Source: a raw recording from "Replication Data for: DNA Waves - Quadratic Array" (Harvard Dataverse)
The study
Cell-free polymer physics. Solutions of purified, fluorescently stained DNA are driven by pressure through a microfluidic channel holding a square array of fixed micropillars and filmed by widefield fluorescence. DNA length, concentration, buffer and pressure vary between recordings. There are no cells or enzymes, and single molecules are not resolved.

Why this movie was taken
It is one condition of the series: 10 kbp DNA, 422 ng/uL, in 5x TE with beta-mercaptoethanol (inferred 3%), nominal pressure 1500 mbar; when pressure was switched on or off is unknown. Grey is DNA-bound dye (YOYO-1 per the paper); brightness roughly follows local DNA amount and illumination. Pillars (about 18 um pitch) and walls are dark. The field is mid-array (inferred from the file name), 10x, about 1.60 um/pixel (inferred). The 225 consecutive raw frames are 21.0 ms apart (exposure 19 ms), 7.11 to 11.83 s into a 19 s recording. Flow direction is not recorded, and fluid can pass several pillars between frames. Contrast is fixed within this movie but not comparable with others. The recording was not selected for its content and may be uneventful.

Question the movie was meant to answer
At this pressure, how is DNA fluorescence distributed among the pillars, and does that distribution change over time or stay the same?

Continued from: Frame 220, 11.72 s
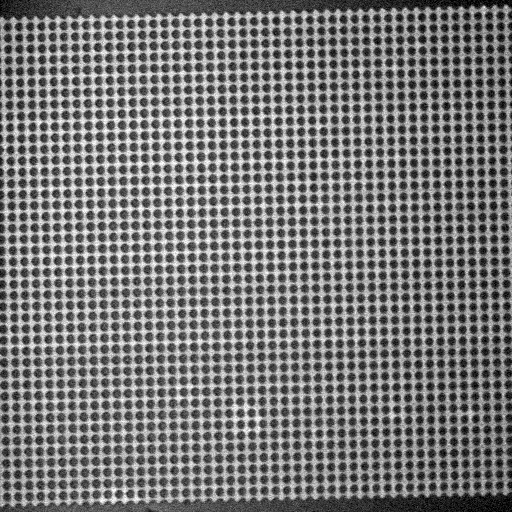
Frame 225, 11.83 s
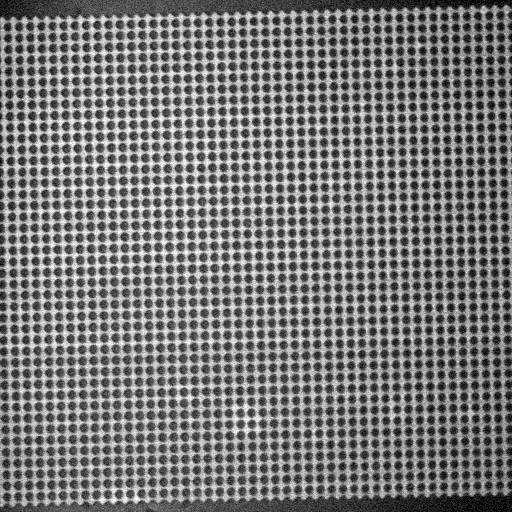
The DNA solution did not visibly change over these last 0.1 s. Fluorescence stays even between the pillars in every consecutive exposure, and the remaining differences are flicker. No bright particle crosses, so the flow is not freshly tested; it was last tracked at about 24 mm/s at 11.49–11.54 s. Both attached patches remain.

For the whole 4.7 s, then, the DNA is nearly uniform while particles show fast, straight flow. The main exception is the episode from about 9.9 to 10.5 s, when several lanes of the upper third became up to 7% richer in DNA and then drained downstream; weaker DNA-poor lanes preceded it from 9.6 s. The 10 kbp chains probably deform at each gap, yet no wave crosses the array, as expected for chains shorter than the row spacing (PMC10893274). Neither stretching nor relaxation is measured here. The movie excludes strong slow or stationary bands, but not fine bands blurred by the flow or a pattern that began outside this time window.

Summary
The system is a solution of 10 kbp DNA coils, perhaps just overlapping, that pressure drives between fixed pillars. Each gap probably stretches the chains and each wider space lets them recoil; if relaxation lagged, elastic stress could sort DNA into bands. No wave or band crossed the array from 7.11 to 11.83 s. The even fluorescence hid the flow until rare bright particles, probably dyed aggregates or debris, drew straight streaks along single lanes. Particles tracked at 8.23–8.27, 8.54–8.59, 9.45–9.49, 9.55–9.62 (two along the lower wall), 9.64–9.66, 10.40–10.42 and 11.49–11.54 s all moved the same way at roughly 20–25 mm/s, given the inferred scale; a very faint pair of streaks suggests the same flow already at 7.40 s. The liquid in view is replaced about every 40 ms. Incoming solution was nearly always equally rich in DNA, except from about 9.9 to 10.5 s, when several neighbouring lanes in the upper third carried up to 7% more. Two attached patches kept their place and brightness. Waves are not expected for DNA shorter than the row spacing (PMC10893274), which fits these 3.4 µm chains; neither stretching nor relaxation was measured.

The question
DNA fluorescence is spread almost evenly among the pillars for most of the recording, with a gradual fall toward the upstream side that is probably illumination, and two fixed patches. It does not stay exactly the same. Averaged along the flow, most lanes hold within 1–2%, but at 9.61–9.8 s one upper lane and the rows beside the lower wall dim by 2–4%, and around 10.2 s five lanes brighten by 4–7% while a few others dim by 1–3%. The excess arrives from upstream, fills the field, drains downstream and is gone by 10.54 s. The frames at 7.11 and 11.83 s look alike, and the change at 10.27 s is too weak to stand out by eye in a single frame.

The movie answers well for strong, slow or stationary patterns, but only partly overall. Each exposure blurs motion over about 21 pillars, so fine bands carried with the flow could be missed, and pressure timing is unknown.

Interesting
1. The DNA-rich lanes near 10.2 s alternated with nearly unchanged neighbours. A parcel of unevenly mixed solution, or DNA shed from a mass upstream, could feed single streamlines; sorting by elastic stress upstream is an alternative. I am confident that the lanes brightened, not of the cause. In recordings of this solution at 100 and 200 mbar the lanes stayed much steadier, while those in which pressure was changed show unequal lanes. Pre-mixing the sample, imaging the inlet at the same time and repeating at 1500 mbar would test it.

2. Particles kept to single lanes past about 40 pillars at similar speeds. This could mean stable flow without elastic sideways swings, with pillar drag setting the speed. I am fairly confident of straight paths, less of stability everywhere, because few lanes were sampled. Sparse tracer beads and sub-millisecond exposures would test it, with DNA-free buffer as control.

3. The lower-half patch persisted in fast flow, and a particle passed its edge at 8.56 s without visible diversion. It may be adsorbed or entangled DNA, or stained debris, that leaves liquid a path. I am confident that it stays put, but not of its identity. DNase, a buffer rinse and focal sections would help.

